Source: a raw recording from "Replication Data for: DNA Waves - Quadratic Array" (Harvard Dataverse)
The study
Cell-free polymer biophysics. Solutions of purified, fluorescently stained DNA are driven by pressure through a microfluidic channel with a square array of fixed micropillars and filmed. DNA length (1 to about 166 kbp), concentration, buffer and pressure vary between recordings. There are no cells or enzymes, and single molecules are not resolved.

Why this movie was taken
It is one condition in that series: 10 kbp DNA, 422 ng/uL, 5x TE with beta-mercaptoethanol (inferred 3%), nominally 100 mbar; when pressure was switched on or off is unknown. Single widefield fluorescence view, 10x, mid-array (inferred). Grey is DNA-bound dye (YOYO-1 per the paper); brightness roughly follows local DNA amount and illumination. The dark lattice is pillars (about 18 um pitch); walls are also dark. About 1.60 um/pixel (inferred). 225 frames, 42.1 ms apart, 25.26 to 34.69 s into a 60 s recording; pairs of raw frames averaged, exposure 19 ms. Contrast is fixed within this movie (gamma 0.8), not comparable with others. Flow direction is not recorded, and fluid can pass several pillars between frames. It was not chosen for its content and may be uneventful.

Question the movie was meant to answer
At this DNA length, concentration and pressure, is the fluorescence across the array uniform and steady, or does it vary in space or time?

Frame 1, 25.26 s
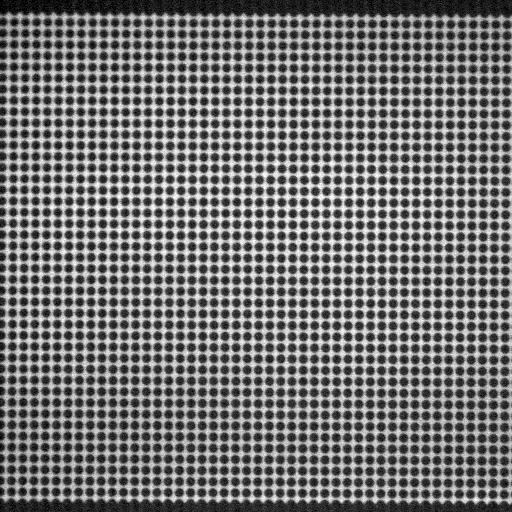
The system is a crowded solution of double-stranded DNA, threaded between fixed pillars and carrying an intercalating dye (YOYO-1 per the paper), so brightness roughly reports local DNA amount. Each 10 kbp molecule is about 3.4 µm long if stretched, but at rest it should coil into a ball with a radius of gyration of a few tenths of a micrometre, far smaller than the gaps. Published overlap concentrations for DNA near this length are roughly 130 to 140 ng/µL [PMC6432451, PMC9611613], so 422 ng/µL is about three times that: neighbours interpenetrate, though chains this short are probably only weakly entangled.

Under pressure, fluid accelerates through each gap and slows beyond it, repeatedly stretching the coils. If they cannot relax between pillars, elastic stress builds; in other polymer solutions this can destabilise flow even without inertia. The movie tests whether such stress redistributes DNA here. Short chains should relax much faster than long ones, but the time is uncertain: I would guess several milliseconds for an isolated coil, whereas scaling down the 1.43 s used for 48.5 kbp DNA in related work [PMC10893274] gives nearer 0.1 s.

At present the DNA fills the gaps evenly from wall to wall, with no depleted bands, dense patches or pillar-side accumulation in the close-up. The smooth dimming, by roughly a third toward the field corners, is probably illumination. One frame cannot show whether the solution is flowing, and a smooth concentration could still hide stretched molecules.

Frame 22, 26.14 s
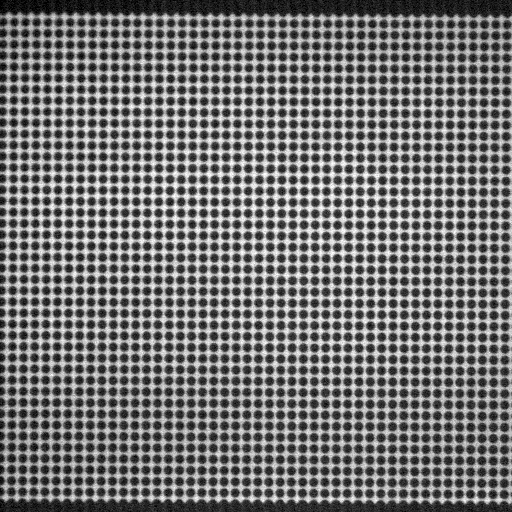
The DNA solution did not visibly change over these 0.88 s: the gaps stay evenly filled, and no dense or depleted band appears, grows or travels between the pillars. The small differences in the close-up are no larger than frame-to-frame noise.

This interval is many times the relaxation time estimated for these short chains, so elastic stress, if the solution is flowing, has had time to build up and show itself as uneven DNA, yet it has not done so at this resolution. Diffusion is unlikely to be hiding such patches. A 10 kbp coil probably diffuses only a micrometre or two in a second, too slowly to erase a dense region spanning several pillars. More likely, none formed here.

The evenness still cannot separate steady flow from fluid at rest, because uniformly stained DNA carries no visible marker of its own movement. Fluctuations much faster than the frame interval, or smaller than a gap, could also go unseen.

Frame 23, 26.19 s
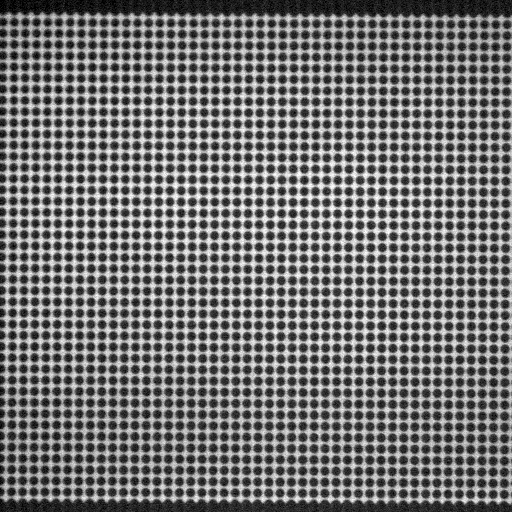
The DNA solution stayed evenly distributed across this single frame step of about 42 ms. The gaps keep the same brightness, and even in the area of greatest difference the changes are fine grain, with no patch spanning neighbouring gaps.

Consecutive frames test something the longer comparison could not: a dense or depleted region carried by the flow could move several pillars in this time, so it should appear as paired brightening and dimming along its path. None is visible, which argues against large, travelling concentration waves at this moment. Because each image averages two exposures, structures that cross many gaps within that time would be smeared out, so weak or very rapid fluctuations remain possible. The step therefore says only that DNA is not being sorted into rich and poor regions strongly enough to see; it does not say whether the coils are relaxed, or moving at all.

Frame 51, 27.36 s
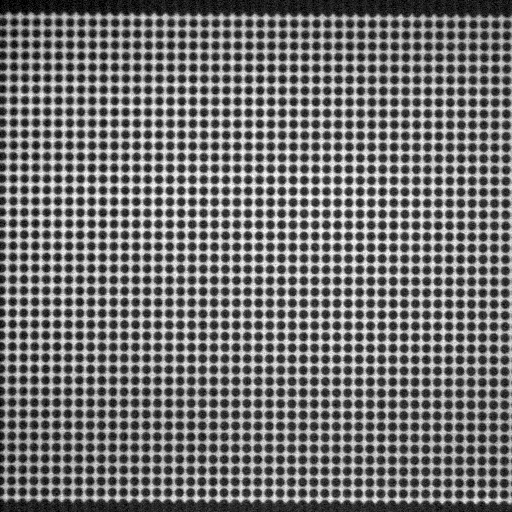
The DNA solution stayed uniform and steady for another 1.17 s. The gaps keep their brightness throughout, and even where differences are greatest they remain grain-like and do not persist, so no DNA-rich or DNA-poor region formed or passed through.

The longer stretch also speaks to slower processes. If DNA were sticking to the pillars or clogging gaps, bright rims or blocked gaps should build up and stay, and none appear. The dye signal does not visibly fade either, but that could mean either that bleaching is slight or that flow keeps bringing in fresh stained DNA, so it does not prove flow.

About two seconds of evenness makes slow growth of concentration waves less likely here, though a longer onset or rare bursts remain possible. It leaves open whether the coils are stretched without being sorted, or not being stretched at all.

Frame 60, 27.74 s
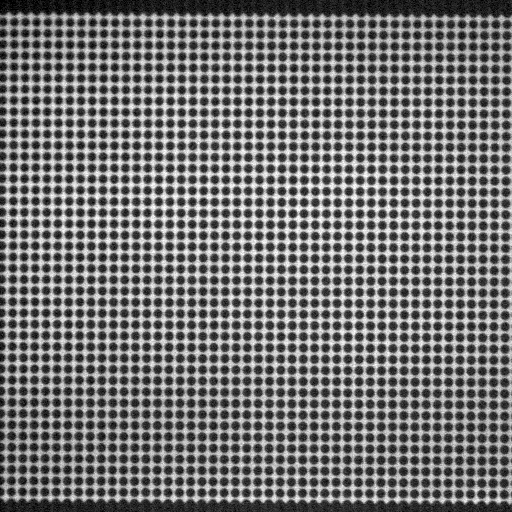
The DNA solution stayed evenly distributed for another 0.38 s. No dense or depleted region appears and moves on between the pillars, and the grain that differs from one moment to the next does not carry over, so it is noise rather than a brief burst of patterning.

The DNA also shows no visible sorting across the channel: the gaps beside both side walls remain filled, with no persistent depleted layer or bright lane. In other flowing polymer solutions, stretched chains can drift away from walls. If that happens here, it must be too weak or confined too close to the walls to resolve at this magnification. Salt in the buffer probably screens much of the repulsion between DNA backbones, but screening alone has not produced visible clumping.

This supports the uniform, steady reading, while leaving open whether the fluid is moving.

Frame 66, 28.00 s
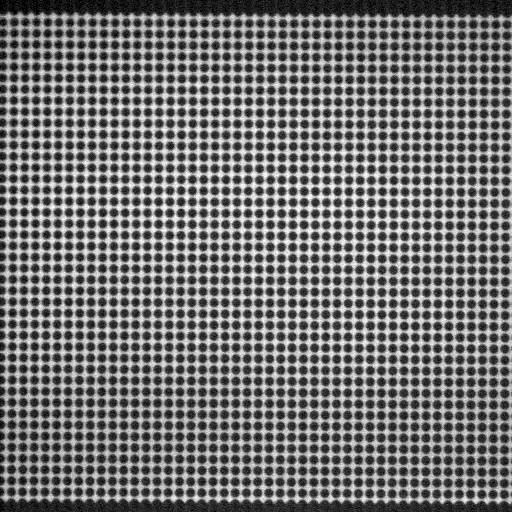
The DNA solution did not visibly change over these 0.26 s. Even where differences are greatest, the gaps keep their brightness and only uncorrelated grain varies, so no concentration wave formed or passed at a detectable level.

The pattern within each repeat of the lattice is also informative. In other polymer solutions, stretched chains can leave elongated strands or depleted wakes behind obstacles, which would make the spaces between successive pillars along the flow differ from the lanes beside them. Here the two kinds of gap carry the same DNA signal to within about 1%, with no wake-like streaks. The crossings between four pillars are about 40% brighter than the narrow gaps, but they stay so everywhere, and blur from the pillar edges across openings only 4 to 5 µm wide probably explains it, so this need not mean DNA is gathering there.

Any flow is therefore leaving no lasting concentration imprint around the pillars, which would follow if the coils are hardly sorted by stretching; fluid at rest would look the same.

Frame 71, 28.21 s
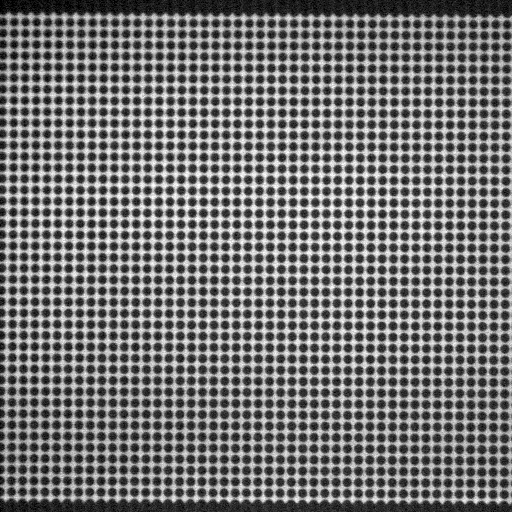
The DNA solution stayed evenly distributed through these 0.21 s. The gaps hold the same brightness from frame to frame, and in the area of greatest difference only fine grain varies, with no dense or depleted patch appearing or moving on, even briefly.

This brightness reports how much DNA is present, not how stretched it is. In other semi-dilute polymer solutions, stress can drive chains toward or away from stretched regions, but this coupling is often weak when chains are short and barely entangled. The coils here could therefore deform at each gap without the solution separating into richer and poorer regions. What the movie supports is narrower: any stress present is not producing a detectable redistribution of DNA over several pillars. Fluid at rest remains an equally good explanation at this point.

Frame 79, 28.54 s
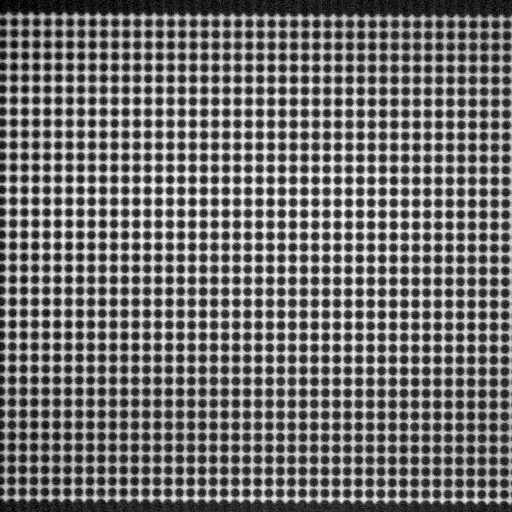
The DNA solution did not visibly change over these 0.33 s: the gaps hold their brightness, and the grain in the area of greatest difference neither persists nor moves on from pillar to pillar.

One refinement concerns how DNA resists being sorted. Overlapping coils exert osmotic pressure on each other, so a crowded region pushes its chains back out, somewhat faster than a lone coil diffuses. By my estimate, a patch several pillars wide would still need tens of seconds or longer to even out, so this restoring force probably opposes patches as they form rather than erasing them unseen between frames.

A remaining blind spot is depth. Widefield fluorescence adds up DNA through the channel's height, so layers richer and poorer in DNA could cancel. Whether the solution is flowing also remains unresolved so far.

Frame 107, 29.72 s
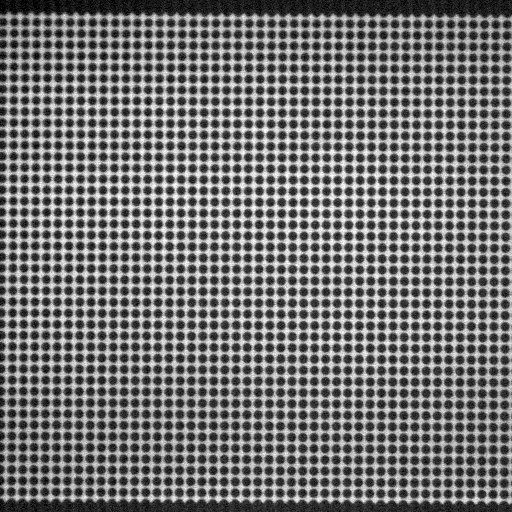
The DNA solution is now seen to be flowing: three faint bright bodies, each only about a tenth brighter than the solution around them or less, enter the field between about 29.3 and 29.5 s and travel the same way along separate lanes between pillars at about 0.9 mm/s. They are probably small DNA aggregates or stained particles carried by the fluid. At that speed the fluid passes about two pillars per frame and takes roughly 20 ms from one pillar to the next. Apart from them the gaps keep their brightness from wall to wall, with no dense or depleted patch spanning several pillars.

About 4.5 s of evenness therefore also says something about the DNA upstream. The solution across this field, some 46 pillars wide, is replaced in about 0.9 s, so if the speed held, the same pillars have been bathed by several successive volumes, each having already passed other pillars. Any concentration waves made earlier in the array and surviving the trip should have been carried into view, and none arrived. The bodies keep to their lanes, so nothing shows the flow swerving sideways either.

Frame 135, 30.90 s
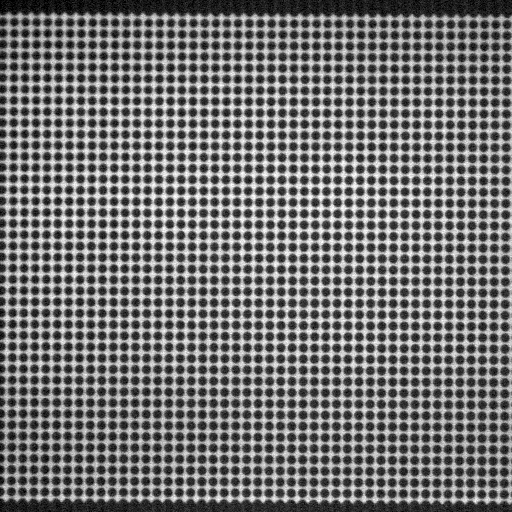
The DNA solution kept flowing along the channel over these 1.18 s while its concentration stayed even. The three bodies already in view travel on and leave by about 30.4 s, and another crosses a different lane from about 30.2 s at nearly 1 mm/s, all the same way. Around them the signal stays level from wall to wall, with no DNA-rich or DNA-poor patch spanning several pillars.

This flow bears on whether the chains stay intact. In other work, illuminated YOYO-1 can nick and eventually cut DNA, and beta-mercaptoethanol is added to suppress photodamage [PMC6735870], as is probably its role here. Shorter fragments would relax faster and build less elastic stress, yet fluoresce about equally, so cutting would be invisible. But at this speed each molecule is lit for only about 0.9 s while it crosses the field, so damage has little time to accumulate. The steady signal likewise probably owes much to fresh stained DNA replacing what was exposed, rather than to an absence of bleaching.

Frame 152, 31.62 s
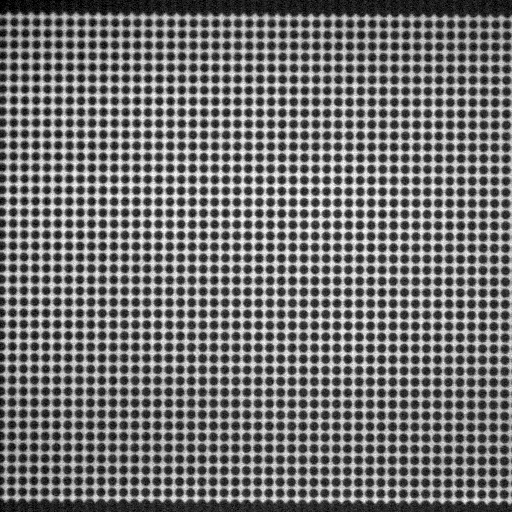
The DNA solution stayed evenly distributed for another 0.72 s, as the last of the bodies carried by the flow left the field at about 31 s. The signal keeps the same level between the pillars and beside both walls, and otherwise only grain varies, with no dense or depleted patch that lasts or moves on.

The flow speed now puts the coils' memory on a scale. At about 0.9 mm/s each molecule reaches the next pillar in roughly 20 ms. If relaxation takes several milliseconds, coils would largely recover on the way; if it is nearer 0.1 s, as scaling down the time used for 48.5 kbp DNA in related work suggests [PMC10893274], they would carry stretch from pillar to pillar. In the second case, uniform fluorescence would mean that this memory is too weak to sort DNA into patches. The movie cannot distinguish these two cases, because it does not show stretch.

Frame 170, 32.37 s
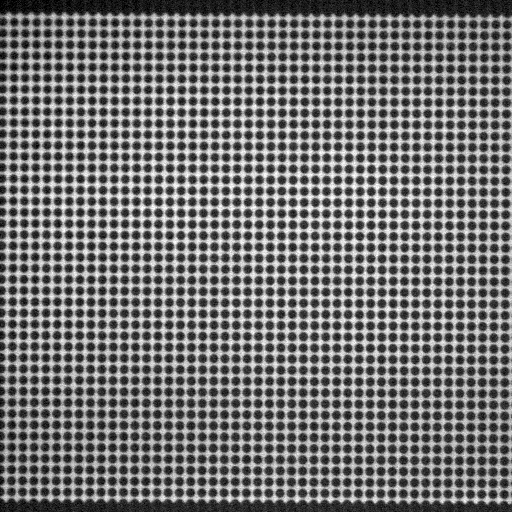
The DNA solution did not visibly change over these 0.75 s. Its signal stays level between the pillars, and where differences are greatest only grain varies, with no DNA-rich or DNA-poor patch that lasts or moves on.

Chain length offers a further possible reason. Double-stranded DNA is stiff over about 50 nm, so a 10 kbp molecule has only some 34 independently orienting segments. By my estimate, pulling it straight would lengthen it about sixfold over its resting end-to-end distance, against more than twentyfold for the longest DNA in this series. Even fully stretched, it would span only about a fifth of the 18 µm pillar spacing, so no single chain could link neighbouring pillars. Carried past pillars by flow of the kind tracked a second or so earlier, these short chains probably have less capacity to store elastic stress, which fits the evenness seen here without proving it.

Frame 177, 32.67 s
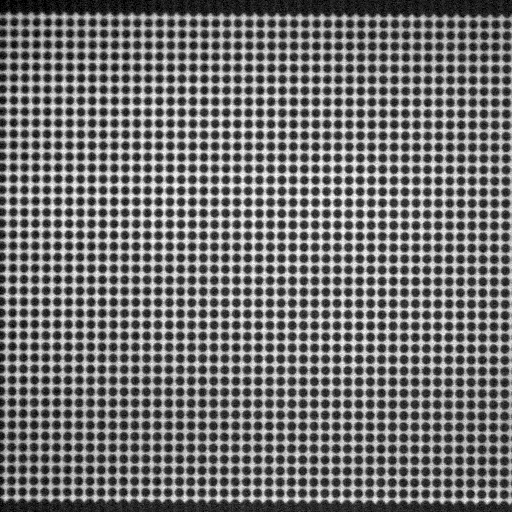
The DNA solution did not visibly change over these 0.30 s. Its signal stays level between the pillars and along both walls, and where differences are greatest only grain varies, so no DNA-rich or DNA-poor patch formed or passed.

The dye adds one caveat to the chain-length argument. Bound YOYO-1 lengthens the double helix, by about 36% at saturation or roughly 0.5 nm per dye [PMC3799460], and alters its charge. The loading here is not given, but closely related work used one dye per 50 base pairs [PMC10893274], which by my estimate would lengthen a 10 kbp molecule by only about 3%. Even at saturation it would reach only about 4.6 µm, a quarter of the pillar spacing, so the chains remain short on the scale of the array. Staining therefore probably does not overturn the idea that they store little elastic stress, though the evenness cannot test it because stretch is not visible.

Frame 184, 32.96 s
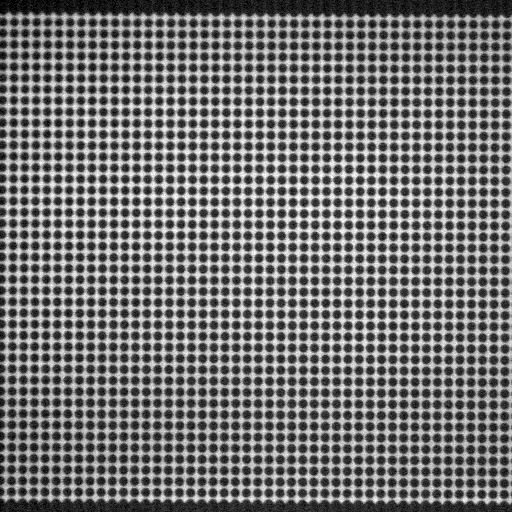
The DNA solution is still flowing: at the start of these 0.29 s another faint bright body enters and moves along its lane between pillars at about 0.87 mm/s, the same way as the earlier ones. Around it the signal stays level between the pillars and up to both walls, so no DNA-rich or DNA-poor patch spanning several pillars formed or passed.

The evenness is what this solution should show if flow does not disturb it. In other work, double-stranded DNA spontaneously separates into ordered, liquid-crystalline regions only at roughly a hundred milligrams per millilitre or more, and this sample holds about 0.4. Although its coils overlap, the DNA fills well under a thousandth of the volume, and its mutual repulsion should favour even spreading. Lasting patches would therefore probably need flow to drive them, or an added attraction such as sticking or condensation. Flow is present, yet nothing shows it redistributing the DNA; the rare bodies hint at a little sticking or aggregation, if they are DNA at all.

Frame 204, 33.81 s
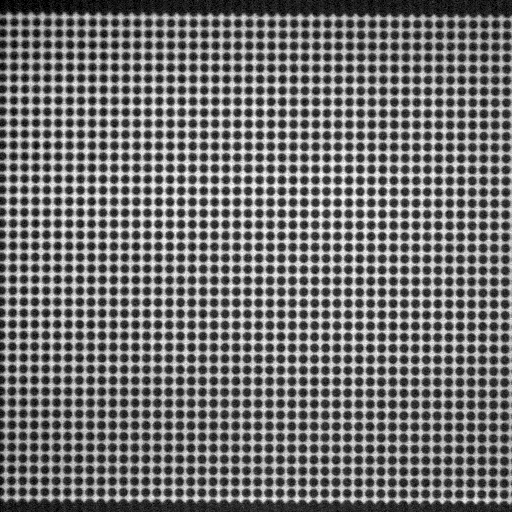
The DNA solution kept flowing with no visible change in its distribution over these 0.85 s: the faint body already in view crosses the rest of the field and leaves at about 33.5 s, while the signal around it stays level between the pillars and up to both walls.

Overlap alone probably does not explain the calm. With an overlap concentration near 140 ng/µL for 10 kbp DNA [PMC9611613], this sample is about three times above it, and below the roughly sixfold excess at which DNA solutions become entangled [PMC6432451]. Yet in related work 48.5 kbp DNA at only about four times its overlap concentration forms regular waves in square pillar arrays when driven fast enough [PMC10893274]. The likelier difference is that shorter chains stretch less and relax sooner, so less elastic stress survives from pillar to pillar. That fits the evenness here, but the movie does not measure stress.

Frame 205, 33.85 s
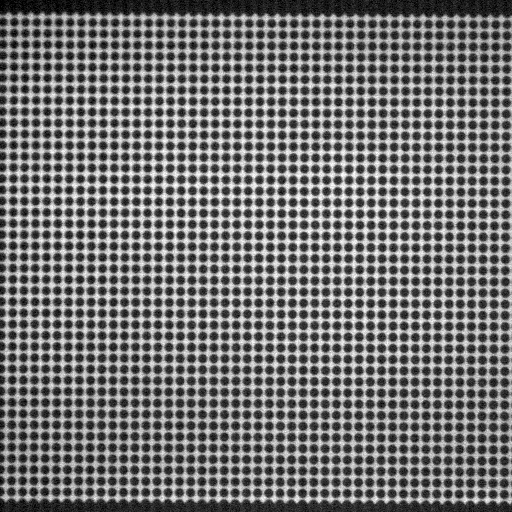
The DNA solution did not visibly change over this single frame step of about 42 ms. Its signal stays level between the pillars, and in the area of greatest difference only uncorrelated grain varies, so no DNA-rich or DNA-poor patch formed or swept through.

Molecule numbers help explain why the solution looks so smooth. At 422 ng/µL, I estimate about 40 molecules of 10 kbp per cubic micrometre. If the channel is about 11 µm deep, as in closely related devices [PMC10893274], each pixel's column holds about a thousand molecules, so random variation in their number should be only about 3%, and probably less because overlapping coils repel one another. The open space between four pillars would hold many thousands, varying by about 1% or less. The grain is therefore probably mostly detection noise, and a visible patch would need thousands of chains to shift together. None did.

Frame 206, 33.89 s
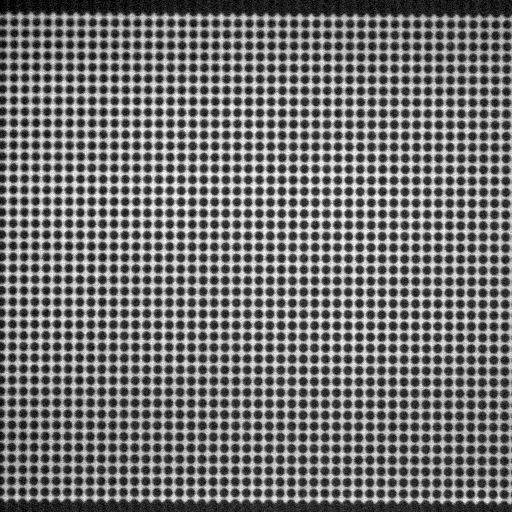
The DNA solution did not visibly change over this frame step of about 42 ms. Its signal stays level between the pillars and up to both walls, and in the area of greatest difference only uncorrelated grain varies, so no DNA-rich or DNA-poor patch formed or swept through.

In this flow, inertia should contribute almost nothing. At the roughly 0.9 mm/s of the bodies tracked earlier, I estimate a Reynolds number of a few thousandths in a gap about 4 µm wide, so only chain elasticity would be likely to make the flow unsteady. The evenness gives no sign of that, and the tracked bodies kept to their lanes at nearly constant speed. Still, fluorescence tests concentration more than motion: fluctuations too small or too brief to divert those few bodies would leave it unchanged. The supported answer is therefore uniform DNA at this resolution, in flow that was orderly wherever it could be followed.

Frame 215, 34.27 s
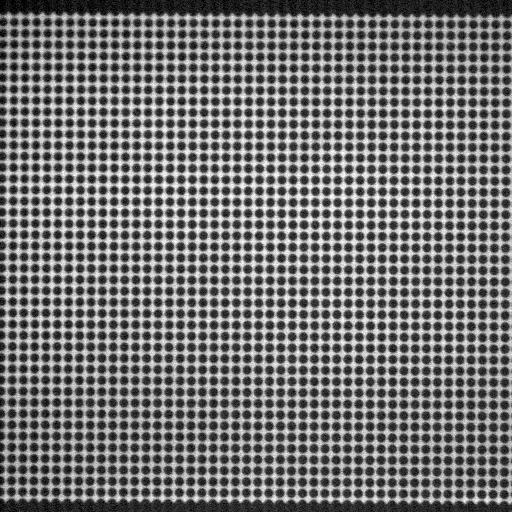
The DNA solution did not visibly change over these 0.38 s. Its signal stays level between the pillars and up to both walls, and in the area of greatest difference only uncorrelated grain varies, so no DNA-rich or DNA-poor patch formed or passed.

The evenness also tests the array upstream. Diffusion, even sped up by mutual repulsion between overlapping coils, would probably need a minute or more to level a patch five pillars wide, whereas flow at about 0.9 mm/s crosses a whole field in about 0.9 s. A strong patch made upstream would therefore reach this field nearly intact. In related work with longer DNA, waves appear after about 50 rows of pillars in a square array [PMC10893274], a distance this mid-array field probably lies beyond. Their absence suggests that this solution, at this speed, does not form them, rather than that it has not yet travelled far enough.

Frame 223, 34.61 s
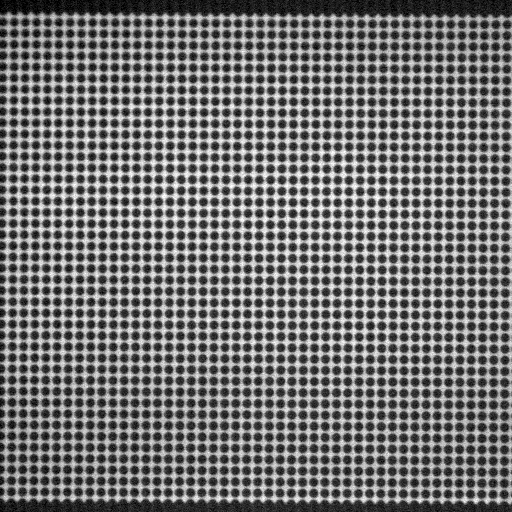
The DNA solution did not visibly change over these 0.34 s. Its signal stays level between the pillars and up to both walls, and in the area of greatest difference only uncorrelated grain varies, so no DNA-rich or DNA-poor patch formed or passed.

The array itself sets how strongly the flow deforms these coils. The openings are only about a quarter as wide as the pillar spacing, some 4 to 5 µm, so fluid drawn into a gap could speed up at most about fourfold, and less where it mostly keeps to the straight lanes. By my estimate, a coil carried along the middle would lengthen at most by about that factor per gap, short of its roughly sixfold limit. Coils near the pillar sides feel shear instead, at a few hundred per second for flow near 0.9 mm/s, enough to deform them if they relax in several milliseconds or more. In other work, sheared DNA repeatedly stretches, tumbles and recoils, so substantial deformation can go on without sorting chains into patches.

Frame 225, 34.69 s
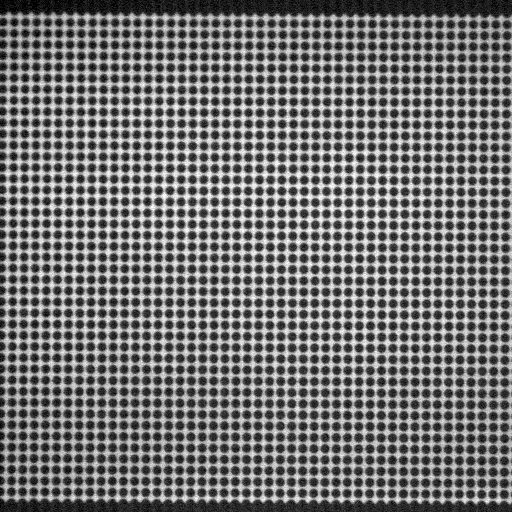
The DNA solution did not visibly change over these 0.08 s. Its signal stays level between the pillars and up to both walls, and only uncorrelated grain varies where differences are greatest, so no DNA-rich or DNA-poor patch formed or swept through.

Over the 9.4 s filmed, the DNA is uniform and steady to within about 1 to 2%. The one real trend is very slow: a lane along mid-channel loses about 1.2% of its signal and one about 85 µm from a side wall gains about 0.7%, each running the length of the field. This probably reflects slightly uneven DNA arriving in different lanes rather than waves, since it creeps steadily while the fluid crosses the field in about 0.9 s.

The solution was flowing whenever it could be followed, at about 0.9 mm/s. Short, barely entangled chains probably store too little elastic stress at this speed to redistribute themselves over several pillars, but the movie does not test that cause, because it shows concentration and a little motion, not stretch.

